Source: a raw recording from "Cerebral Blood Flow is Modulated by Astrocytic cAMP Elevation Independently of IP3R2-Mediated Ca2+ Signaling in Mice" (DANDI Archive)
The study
The authors ask whether a rise in astrocyte cAMP changes the diameter of brain vessels, and whether that needs calcium release through IP3R2. A bacterial adenylyl cyclase that makes cAMP under blue light (bPAC) is expressed in mouse cortical astrocytes by AAV. Astrocyte cAMP, astrocyte calcium or labelled plasma is imaged.

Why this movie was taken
It is one of many recordings, from the control group compared with bPAC mice; what the controls express besides the indicator is not stated. Female C57BL/6j mouse, 11 weeks, ketamine-xylazine anaesthesia; somatosensory cortex from above, one-photon macroscope, 560 nm excitation. Left: red astrocytic calcium indicator, brighter as calcium rises; vessels are dark, single cells unresolved. Right: smoothed change from the first 14 s (mid-grey none, white +20%, black -20%). A 25 ms blue-light pulse is expected at about 14 s, inferred from other recordings, not stored or clearly visible here. The clip is raw frames 255-704 of 1600, taken at 5 Hz, three averaged per frame (0.6 s), 0-89.4 s. Motion and bleaching are uncorrected; blood volume, movement and bleaching also alter brightness. Scale not recorded; orientation may be rotated or mirrored.

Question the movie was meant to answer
In a control mouse, does the astrocyte calcium signal or the vessels' appearance change around the expected light pulse, and if so when and where?

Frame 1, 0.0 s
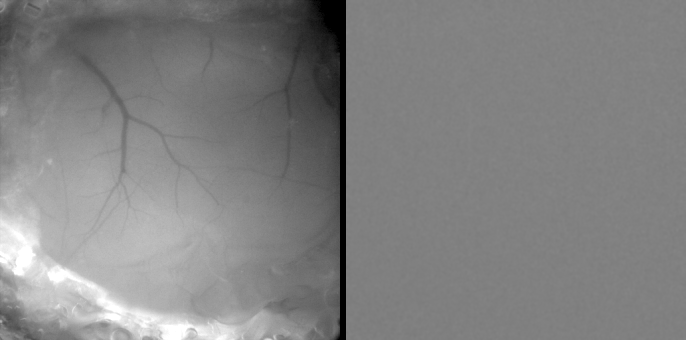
The astrocytes of this anaesthetised mouse's somatosensory cortex form a near-continuous sheet whose fine processes contact synapses and whose endfeet wrap the vessels, placing them between neural activity and blood flow. In other work, their calcium rises largely through IP3R2-gated release from the endoplasmic reticulum, often driven by noradrenaline and other Gq-coupled signals, while cAMP runs through a separate, Gs-linked route that can interact with it. bPAC is meant to drive that cAMP route with blue light. This animal is a control, so it tests what the pulse, anaesthesia and time do without that drive.

The indicator glows diffusely across the exposed cortex, pooling many astrocytes, and pial vessels branch over it as dark trees because haemoglobin absorbs the light and the blood carries no indicator. Whether these trunks are arteries or veins cannot be told from this frame. The very bright border is probably tissue or cement at the window's edge rather than high astrocyte calcium.

The astrocyte network is at rest for now: the change map is almost uniformly neutral, with no calcium wave or hotspot and no vessel outline. That is partly expected, since this moment belongs to its own reference period, before the expected pulse.

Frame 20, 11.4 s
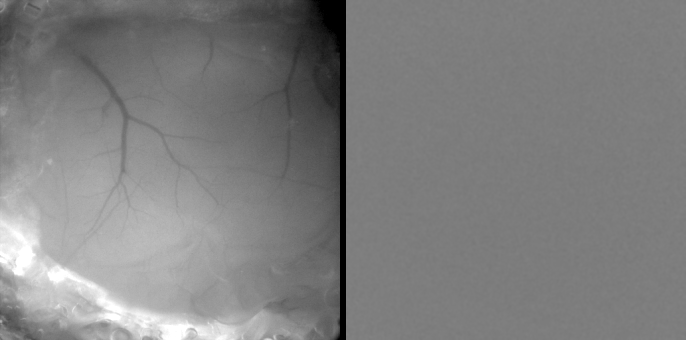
The astrocyte network stays quiet through these 11 seconds, with pooled calcium holding within about half a percent of its resting level and no patch of cortex rising or falling apart from the rest. Ketamine-xylazine probably contributes: in other work, anaesthesia strongly suppresses the spontaneous astrocyte calcium events seen in awake mice, and xylazine, an α2 agonist, reduces noradrenaline release. Small events in single processes or endfeet could still be occurring, since this view averages them away.

The pial vessels keep their course and apparent width, but their shadows pulse faintly. Trunks and branches darken together near 1.8 and 7.8 s and lighten in between, by a few tenths of a percent. The whole tree changes with the same sign and the tissue does not shift, so the blood probably absorbs slightly more, then less, light through its volume, oxygenation or an unresolved change in diameter. Vasomotion or slow pressure waves could do this. So could an undersampled heartbeat, because under this anaesthetic mouse hearts beat at roughly 3-5 Hz [PMC8222234], close to the 5 Hz imaging rate. Whatever its source, the rhythm is present before the expected pulse.

The map is very slightly darker at 11.4 s, too faint and diffuse to read as a calcium fall.

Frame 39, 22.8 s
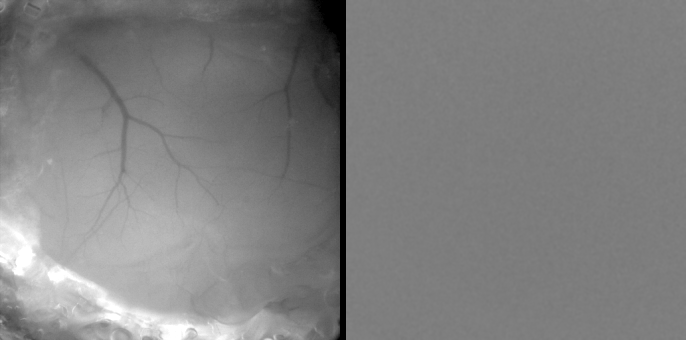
The astrocytes show no visible calcium response in the nearly nine seconds after the expected pulse. The pooled signal is flat across 14 s, moving by no more than its usual flicker, with no wave, hotspot or cortex-wide rise. In other work, Gq-driven release through IP3R2 raises astrocyte calcium within seconds, so a large, synchronous release of that kind probably did not occur here. This view could have shown one: in a bPAC mouse recorded the same way, the cortex brightened by about 20% within roughly seven seconds of the pulse. Slower or weaker responses remain possible.

The pial vessels also keep their calibre, and their faint shared pulsation carries on through the pulse time, one cycle about every 5.7 s, with no jump in rate or size. That matters because blue light alone can relax arteriolar muscle and dilate surface arterioles in mice without any light-sensitive protein; that effect needs about half a millijoule, and whether heat causes it is unsettled [PMC5290324]. If the pulse arrived as expected, light without bPAC has so far left both astrocyte calcium and visible vessels unaltered at this resolution.

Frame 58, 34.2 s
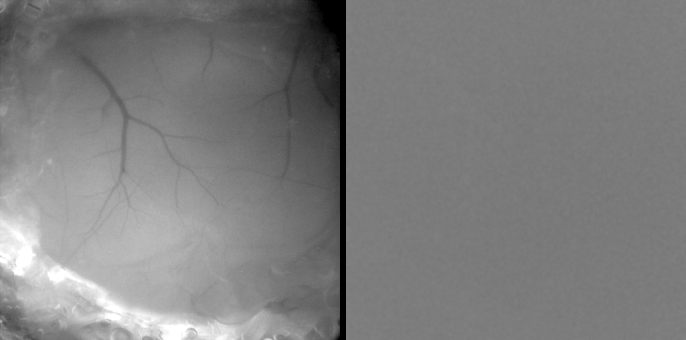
The astrocyte network is still quiet about 20 s after the expected pulse, so the search now extends past a fast calcium release into the window where a slower response could have appeared. No wave, hotspot or regional rise develops between 22.8 and 34.2 s. This makes a delayed, widespread calcium rise less likely so far, though weak or local endfoot signals would still be averaged away.

The cortex instead begins to dim, to about 0.8% below its reference by 34.2 s, while the bright border falls by roughly 0.5%. Indicator bleaching, a little more light-absorbing blood in the capillary bed or a small calcium fall could explain the stronger loss over cortex, and this signal cannot separate them.

The pial trunks and branches keep their visible width, but their shared pulsation is at its clearest so far: the trunk shows as a thin darker trace near 25-26 s and again near 32-33 s, with a lighter phase between. Swings this small, in both directions and returning each time, continue the rhythm seen before the expected pulse and are not a lasting dilation or constriction.

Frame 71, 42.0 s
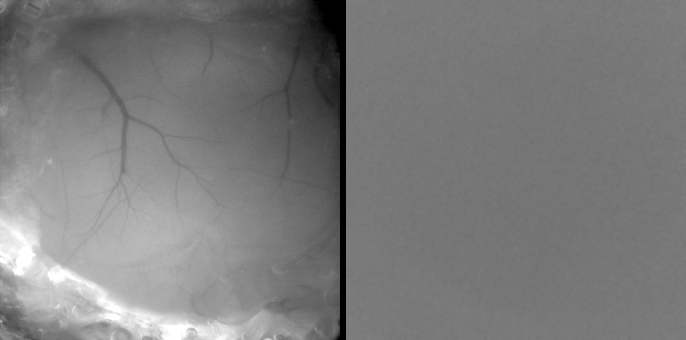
The astrocytes still show no calcium response nearly 28 s after the expected pulse, with no wave, hotspot or separate region rising. The cortex dims further, from about 0.8% to 1.3% below its reference, and touches 1.5% in the frame at 42.0 s. The drift is broad but not uniform: the exposed cortex loses more than the bright border, which is down by about 0.8%, and the change fades softly toward the window's edge. That pattern fits indicator bleaching or a slightly higher blood volume absorbing more light; astrocytes lowering their calcium a little together cannot be excluded. None of these is timed to the pulse.

The pial trunks and branches keep their calibre while their shadows go on pulsing, lighter near 35.4 and 40.2 s and darker near 37.8 s. The blood in them therefore keeps changing its absorption by a few tenths of a percent, without a visible change in large-vessel width. In this control, time under anaesthesia and imaging light may thus produce a weak baseline drift, which matters when judging slow changes in bPAC mice.

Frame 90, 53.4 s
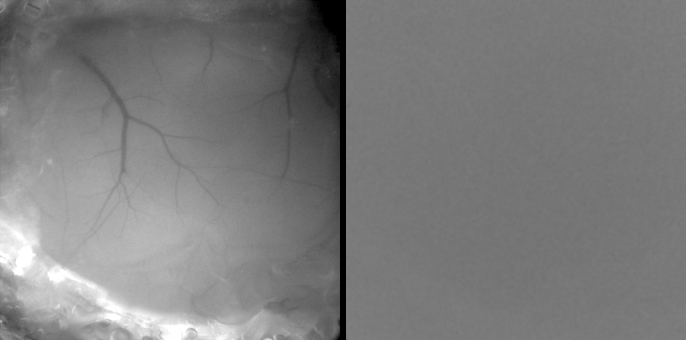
The astrocytes remain quiet to about 39 s after the expected pulse. Their pooled calcium signal shows no wave, hotspot or sustained rise between 42.0 and 53.4 s, making a delayed, cortex-wide calcium response still less likely in this control.

The slow dimming continues underneath a brief reversal. The cortex lightens by about 0.7% within roughly a second near 44 s, then falls again, so that averaged over a few seconds it goes from about 1.3% to 1.6% below its reference. The bright border rebounds at the same moment, so the reversal is shared across the field and does not look like astrocytes raising their calcium; small changes in illumination, tissue position or blood volume are more likely. Bleaching alone would not recover, but it can still supply the steady fall beneath such swings.

The pial trunks and branches keep their visible calibre. Their shadows darken together near 45.6 and 51.0 s and lighten near 48.0 s, the same faint rhythm as before, so there is still no lasting dilation or constriction. Small diameter changes remain below what this view can resolve.

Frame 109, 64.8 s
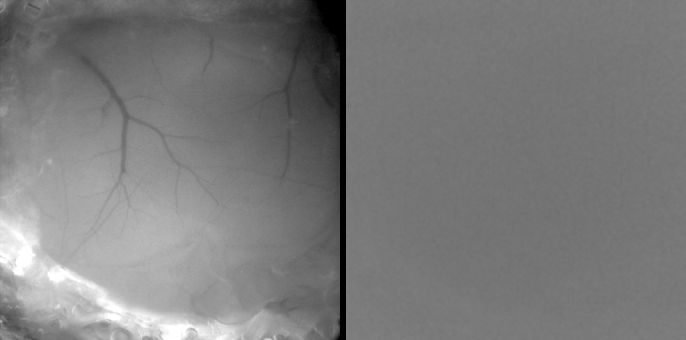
The astrocytes remain quiet to about 51 s after the expected pulse: their pooled calcium signal shows no wave, hotspot or sustained rise between 53.4 and 64.8 s. Without bPAC to raise cAMP, the pulse has no visible delayed effect on the network at this scale.

The cortex keeps dimming, from about 1.6% to 2.0% below its reference, beneath frame-to-frame flicker. The bright border falls too, but by little more than half as much, to about 1.1%. A fall centred on the cortex favours a cause within it, such as indicator bleaching or more absorbing blood, over dimmer illumination alone; a small fall in astrocyte calcium still cannot be separated from these.

The pial trunks and fine branches keep their calibre, so no late dilation or constriction is visible. Their shared pulsation persists, with a clear darkening near 60.6 s, and now cycles about every 4.5-5 s, quicker than the nearly 6 s seen around the expected pulse. A small drift in a vascular rhythm or in an undersampled heartbeat could each produce that.

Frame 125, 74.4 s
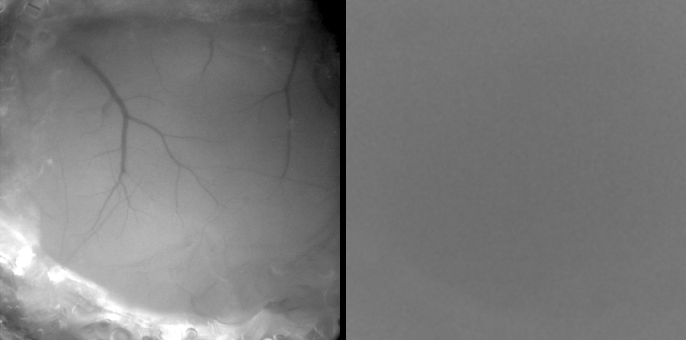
The astrocytes remain without a calcium rise a full minute after the expected pulse, as no wave, hotspot or separate patch brightens between 64.8 and 74.4 s. The cortex instead dims a little further, from about 2.0% to 2.3% below its reference, touching 2.5% in the frame at 74.4 s, though neighbouring frames flicker by a similar amount.

The bright tissue or cement at the border is down only about 1.3%, and a soft boundary follows the window's edge. This continues to favour a source in the cortex over uniformly dimmer illumination. Indicator bleaching and slightly more absorbing blood are both plausible. A small fall in resting calcium cannot be excluded, but the change is gradual and not timed to the pulse.

The pial vessels keep their visible calibre. Their shadows still pulse together, darker near 65.4, 69.6 and 74.4 s and lighter between; at 68.4 s the trunk can just be made out as a pale trace. Because each swing reverses within seconds, this is rhythmic blood absorption and not a lasting narrowing.

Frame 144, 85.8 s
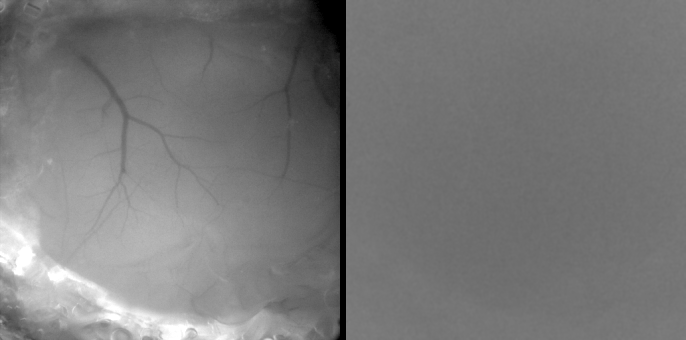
The astrocytes remain without a visible calcium response almost 72 s after the expected pulse: no wave, hotspot or patch rises between 74.4 and 85.8 s. The cortex eases down more slowly than before, from about 2.3% to 2.6% below its reference, against about 1.5% for the bordering tissue or cement. That contrast fits slow indicator bleaching, since a border with little indicator would bleach differently, but slightly more absorbing blood or a small fall in resting calcium could also contribute.

The pial trunks and branches keep their course and visible calibre. Their shared pulsation lightens the shadows near 77.4 s and darkens them near 79 s, then becomes less regular.

So far, this control shows no widespread calcium or large-vessel response that can be tied to the pulse, only gradual dimming and a faint vascular rhythm that was already there beforehand. This is what would be expected if light without bPAC does not drive the astrocytes, but the pulse itself is unconfirmed, and local endfoot calcium or small diameter changes would be missed here.

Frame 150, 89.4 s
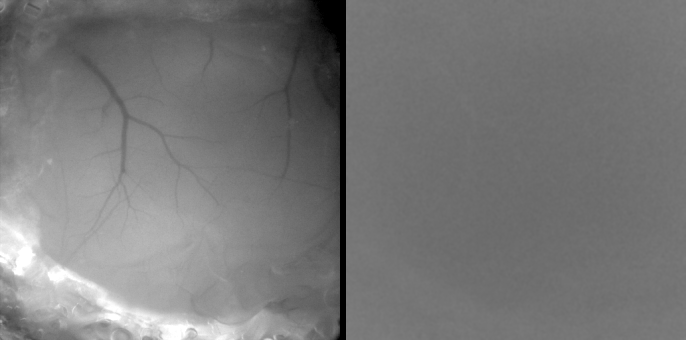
The astrocytes end the clip as they began, without a visible calcium response: about 75 s after the expected pulse, no wave, hotspot or patch rises between 85.8 and 89.4 s. The exposed cortex reaches about 2.7% below its reference, against about 1.6% for the bordering tissue or cement. This continues the slow dimming, which probably includes indicator bleaching, though more absorbing blood or slightly lower resting calcium remain possible.

The pial vessels keep their visible calibre. A barely lighter trace follows the largest trunk through these last seconds, about 0.3% above the cortex beside it in the change map. It is about as high as earlier crests of the vessels' pulsation, sitting on a slow relative lightening of the shadows. The tissue has not shifted enough to explain it and the trunk's apparent width is unchanged, so I would not call it a constriction; scattered light that bleaches less than the cortex could supply the slow part.

For this control, then, the answer is no visible calcium or large-vessel response around the expected pulse, only gradual dimming and an ongoing faint vascular rhythm. One recording with an unconfirmed pulse cannot show whether bPAC mice differ, nor test the role of IP3R2.

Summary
Astrocytes link synapses to vessels through fine processes and endfeet. In other work, IP3R2 releases their stored calcium after Gq-coupled signals such as noradrenaline, while Gs-coupled signals raise cAMP. In this control, no bPAC drives cAMP, so the recording shows how the anaesthetised cortex behaves without that drive.

From 0 to about 14 s, the astrocytes' pooled calcium signal was nearly steady, partly because these frames define the reference. After the expected pulse, no calcium wave, hotspot or sustained rise appeared through 89.4 s. The cortex instead dimmed gradually: about 0.8% by 34 s, 1.6% by 53 s, 2.3% by 74 s and 2.7% at the end, with a brief reversal near 44 s that the border shared. From about 30 s, it was measurably darker than the bordering tissue or cement, which ended about 1.6% down. Indicator bleaching probably contributes, but more absorbing blood or lower resting calcium could too.

The pial vessels kept their course and visible calibre, but their shadows pulsed together throughout, by a few tenths of a percent. Each cycle lasted roughly 6 s early on and 4-5 s later.

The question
The movie answers this partly. No calcium response or large-vessel change is visible around 14 s: the pooled signal is flat from 13.2 to about 22 s, and the vessels' rhythm runs through the expected pulse without a jump in rate or size. No delayed rise follows at 53.4, 74.4 or 89.4 s. The indicator signal does fall over the cortex, but gradually, with no step at the expected pulse. A large response would have been seen, since a bPAC mouse recorded the same way brightened by about 20% within some seven seconds. Three other recordings of anaesthetised controls, one from this mouse, also show no such rise and dim by about 2.5-7%. The pale trunk at 89.4 s resembles earlier crests of the vessels' rhythm and is not a constriction.

The answer is incomplete because the pulse is unconfirmed, single endfeet and small diameter changes are unresolved, and blood volume affects the calcium signal. One control cannot show what bPAC or IP3R2 does.

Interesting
First, the dimming is stronger over the cortex than at its border, from about 30 s to the end. It could mean bleaching, rising microvascular blood volume or falling resting calcium. I am confident in the pattern but not its cause. A calcium-insensitive red fluorophore in astrocytes, combined with haemoglobin reflectance imaging, could separate these.

Second, the shadows of the whole pial tree deepen and lighten in step about every 4-7 s, before and after the expected pulse, with no tissue shift and no measurable change in width. I am confident in the rhythm but not its source. Vasomotion or slow pressure waves could change blood volume or oxygenation; other work measures slow arterial oscillations in anaesthetised mice at 0.06-0.2 Hz [PMC12285523], and this rhythm sits at or just above the fast end. An undersampled heartbeat, close to the 5 Hz imaging rate, could look the same. In another anaesthetised recording of this mouse the rhythm is weaker and less regular. Imaging at 30 Hz or more with heart and breathing recorded, plus two-photon diameters of arteries and veins, would decide.

Third, no spontaneous calcium surge crosses the cortex in 89 s, yet in an awake recording of the same mouse the cortex brightens repeatedly, by up to about 15%, including before its light pulse. Large surges are therefore detectable at this scale and absent here. Ketamine-xylazine may suppress noradrenaline-linked astrocyte activity; that cause is a guess. Repeated awake and anaesthetised recordings with a noradrenaline sensor and cellular resolution would test it and show whether small events survive.

